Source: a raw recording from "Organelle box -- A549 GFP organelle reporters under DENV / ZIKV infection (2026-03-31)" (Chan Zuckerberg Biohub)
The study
Live A549 human lung adenocarcinoma cells, each well carrying one GFP-tagged organelle marker, were imaged in 3D every 6 hours on a spinning-disk confocal. Conditions were two uninfected replicate wells, dengue virus and Zika virus. With this marker the record lists only uninfected wells (A4, B4) and a dengue well (C4).

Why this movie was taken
It is one uninfected control field, from well B4, in a collection made to follow organelles with and without infection; it was not chosen for any event. Left: GFP-PEX3, a peroxisome marker, as a maximum projection that may not span the full cell depth (reduced in size, gamma 0.7, fixed contrast; the brightest parts can saturate). Right: label-free phase reconstructed from brightfield, one plane. No nuclear, membrane or infection channel is shown. Scale 0.352 µm per pixel. There are four frames, at 0, 6, 12 and 18 h after the first; cells can move, divide or detach unseen between them. Bleaching, drift and focus are uncorrected. Fields of one well may overlap and are not independent replicates.

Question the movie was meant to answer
In uninfected cells, what do the PEX3 signal (distribution, brightness, differences between cells) and the cells' number, shape and spread look like over 18 h, and does anything change?

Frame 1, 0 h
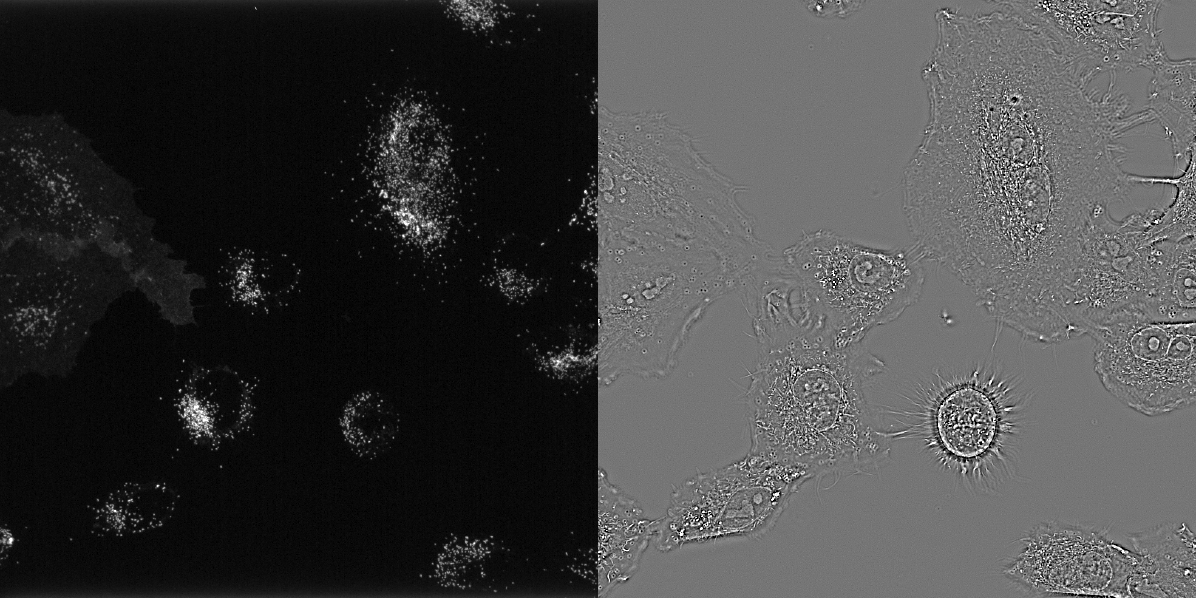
PEX3 sits in the peroxisome membrane, where it docks PEX19 carrying newly made membrane proteins, so GFP-PEX3 marks the organelles that oxidise very-long-chain fatty acids and break down hydrogen peroxide. Peroxisomes grow, divide, travel mainly along microtubules in mammalian cells (PMC5888202), and are removed by pexophagy. They also host the antiviral adaptor MAVS. In other work dengue and Zika capsid proteins bind PEX19 and lower peroxisome number, although a Zika capsid mutant that cannot bind PEX19 still did so (PMC8874546). This uninfected field shows the baseline against which dengue would be judged.

The cells are sparse, mostly flat and spread, with open substrate between them. In most, PEX3 marks separate puncta gathered around the nucleus, often denser on one side, probably near the centrosome, while the thin margins hold few. Abundance varies: one very large cell, which appears to have two nuclei, carries hundreds of puncta, plausibly matching its size, and most already lie on the side of the nuclei facing open substrate. Two broad neighbours instead combine sparser puncta with a diffuse haze reaching their edges, brightest where the cells meet; this could be PEX3 outside peroxisomes, free GFP or autofluorescence. One cell has rounded up on radiating retraction fibres, with its peroxisomes around a darker centre crossed by a bar in the phase view. That bar is probably a metaphase plate seen edge-on, so the cell is more likely in mitosis than losing adhesion, though no DNA marker confirms it.

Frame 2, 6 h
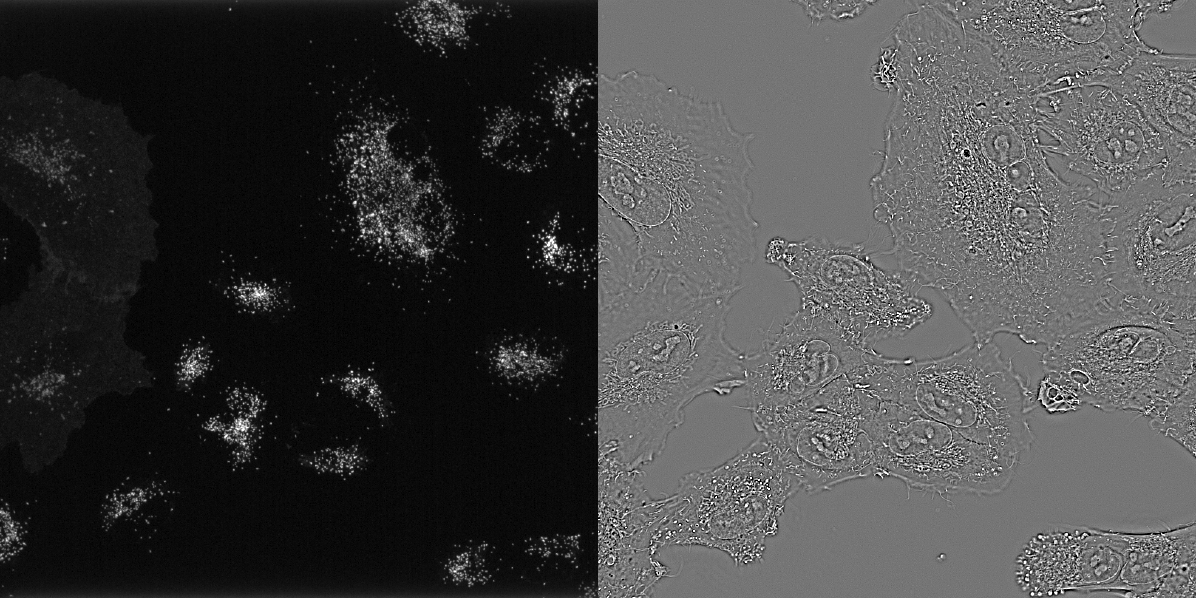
The rounded cell was most likely in mitosis: two flattened, adjoining cells now occupy its place, each with its own nucleus and a perinuclear group of PEX3 puncta. They lie on either side of the line where the bar stood, as expected if that bar was a metaphase plate. Both would have inherited peroxisomes when the cytoplasm was split, then respread. The division itself fell between frames, so migration remains possible. Just beside them, the broad cell with a lopsided peroxisome cluster has also given way to two smaller cells with separate clusters, plausibly a second division, though less certain.

The giant cell has pushed its free edge roughly 17 µm into the open substrate. It keeps its abundant peroxisomes on that side of the nuclei, about 90% of the signal as against 86% before. The clearer change is that the bright patches have loosened and puncta have largely cleared from over the nuclei, which now show as two large ones with a small third between them, perhaps a micronucleus. Microtubule-based repositioning as the nuclei shifted probably explains this.

The two hazy cells have spread into broad lamellae, and their haze is almost unchanged in brightness away from the zone where they meet. That argues against strong bleaching or falling expression. Cells have also moved into the gap beside the giant cell, so the culture is filling in without any general loss of peroxisomes.

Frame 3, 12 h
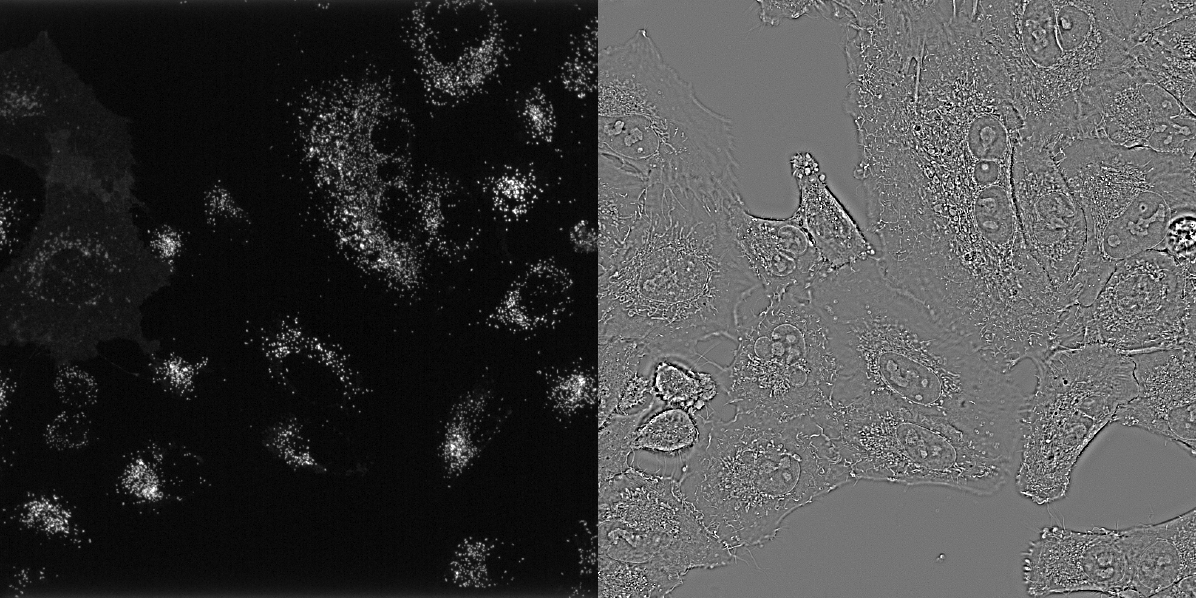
The culture keeps proliferating and closing ranks. Two compact, refractile cells now sit side by side below the hazy pair, each with a dim shell of PEX3 puncta around a dark centre. They are most likely recent sisters, their similar sparse puncta and nearly equal PEX3 signal fitting a shared inheritance; their mother cannot be identified. In other mammalian lines peroxisomes gather at the spindle poles and are passed on in equal numbers (PMC2633614). Two small cells also stand where the lone elongated cell was, either its daughters or one incomer. Another compact, strongly refractile body, carrying both PEX3 puncta and diffuse signal, has appeared at the edge of the field, with its fate unresolved.

The giant cell keeps advancing, its free edge about 9 µm farther on. Its peroxisomes form a crescent along the same side of its nuclei, about as one-sided as before, so the asymmetry is held rather than growing while the cell moves. A neighbour pressed against the opposite side keeps its own separate cluster. Elsewhere several clusters have opened into arcs or rings around clear nuclei, probably as cells flatten and microtubule transport redistributes organelles.

The haze persists at similar brightness and is still stronger where the two hazy cells meet, consistent with overlap of cell-filling signal. Puncta remain abundant elsewhere, with no general loss.

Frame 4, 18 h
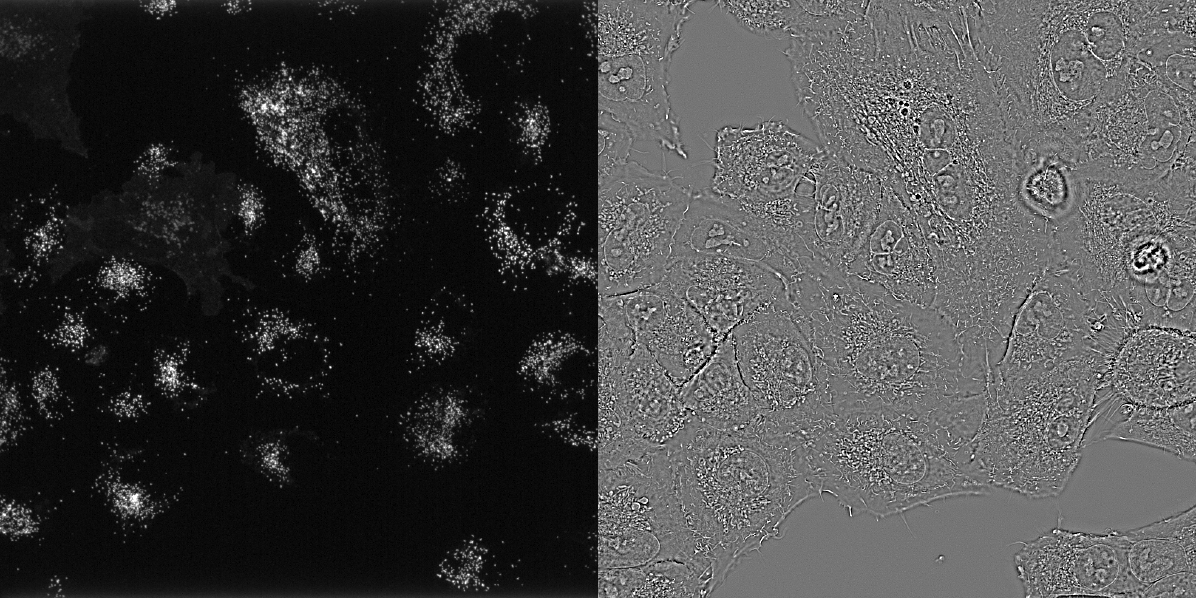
The culture goes on dividing and packing together, without any general loss of peroxisomes. The two refractile cells seen at 12 h are gone, and small flat cells with separate PEX3 clusters fill that area behind tight borders. This supports sisters that respread, although unseen movement leaves their pairing uncertain. A small refractile fragment with weak diffuse GFP signal lies on or in one of these flat cells, so cell debris there is also possible.

The giant cell has advanced again, by roughly 17 µm, into the remaining gap. Its densest peroxisomes lie on the advancing side, with a sparser group beyond the nuclei, so the whole organelle field travels with the migrating cell. Farther over, the cell with the brightest puncta appears to have opened its cluster into a wide ring around its own large nucleus.

The compact body near the edge probably persists beside that ring, at the border with the next cell. It stays refractile and coarsely textured, with diffuse PEX3 signal rather than clear puncta. Six hours is long for mitosis, so dying is likelier. A smaller rounded cell now sits beside the giant, and no flat cell remains where the giant's neighbour lay, so that neighbour may have rounded up or moved off; its dim PEX3 may reflect lying above the sampled depth. At the edge, a large cell has drawn in on retraction fibres, its puncta in a crescent around a clear centre, which suggests early mitotic rounding or loosening adhesion.

The two hazy cells have probably separated. Their haze stays within cell outlines, and the brighter contact zone is gone, which favours overlap.

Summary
PEX3 marks the membranes of peroxisomes, which oxidise very-long-chain fatty acids and break down hydrogen peroxide; their numbers depend on growth, division and pexophagy, and their placement largely on microtubules. At 0 h sparse, spread A549 cells carry mostly perinuclear puncta, and one cell has rounded up on retraction fibres with a probable metaphase plate. By 6 h two flat cells occupy its place, each with its own peroxisome cluster, so it most likely divided and shared its peroxisomes. Two compact cells with dim shells of puncta at 12 h have been replaced by flat cells at 18 h, again suggesting division and respreading. A giant cell with two large nuclei, and a small third visible from 6 h, holds most of its peroxisomes on its advancing side in every frame while its free edge moves about 44 µm in 18 h. A compact, refractile body near one edge at 12 and 18 h may be a dying cell. The culture fills most of its gaps without general peroxisome loss.

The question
The movie answers this partly. All four frames show separate, mainly perinuclear PEX3 puncta whose layout shifts among clusters, arcs and rings. Typical puncta brightness rises only slightly, by about 14% from 0 to 18 h, so there is no sign of bleaching or loss. Detected puncta roughly double, from about 780 to 1,520; dense clusters are undercounted. Visible cells also roughly double through probable division and entry into the field, so peroxisomes per cell show no clear change. Three other uninfected fields, from both wells, likewise gain puncta with little change in brightness. Cells differ strongly: the giant cell has the most puncta, and two cells combine sparse puncta with haze. Cell-free substrate falls from about 38% of the field to 10%, and cells become smaller and more crowded; rounded cells are few. Six-hour gaps hide individual fates, while projection depth and focus limit comparisons. One field cannot represent the well or show a dengue effect.

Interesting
1. Haze persists in two cells from 0 to 18 h at nearly constant brightness, beside cells with almost none; no comparable cell-filling haze was seen in three other uninfected fields. It is generally no stronger over nuclei than over thin lamellae, and roughly doubles where the cells overlap. That fits a membrane-associated pool, such as PEX3 outside peroxisomes, somewhat better than free GFP, which would be expected to fill nuclei and thick regions; autofluorescence remains possible. Spectral controls, GFP immunoblotting of sorted cells and co-staining for PEX14, catalase and other membranes would help.

2. The giant cell's peroxisomes are already about 86% on one side of its nuclei at 0 h and stay near 90% afterwards, while that side advances in every interval (roughly 17, 9 and 17 µm) and the nuclei follow. The asymmetry therefore accompanies steady migration; the movie cannot say which came first. Organelle position may follow the microtubule array of a polarised cell, but this is one cell. Image tubulin, centrosomes and peroxisomes every few minutes, with nocodazole.

3. At 18 h the refractile body lies at the margin of a flat cell's wide PEX3 ring, where it meets the next cell, and the ring itself surrounds that cell's large nucleus. The ring therefore needs no displacement by the body. The body has diffuse PEX3 signal, which could mean membrane breakdown in a dying cell or simply out-of-focus puncta. Whether neighbours later engulf it is unknown; membrane-labelled z-stacks, a caspase reporter and a lysosomal marker could decide.

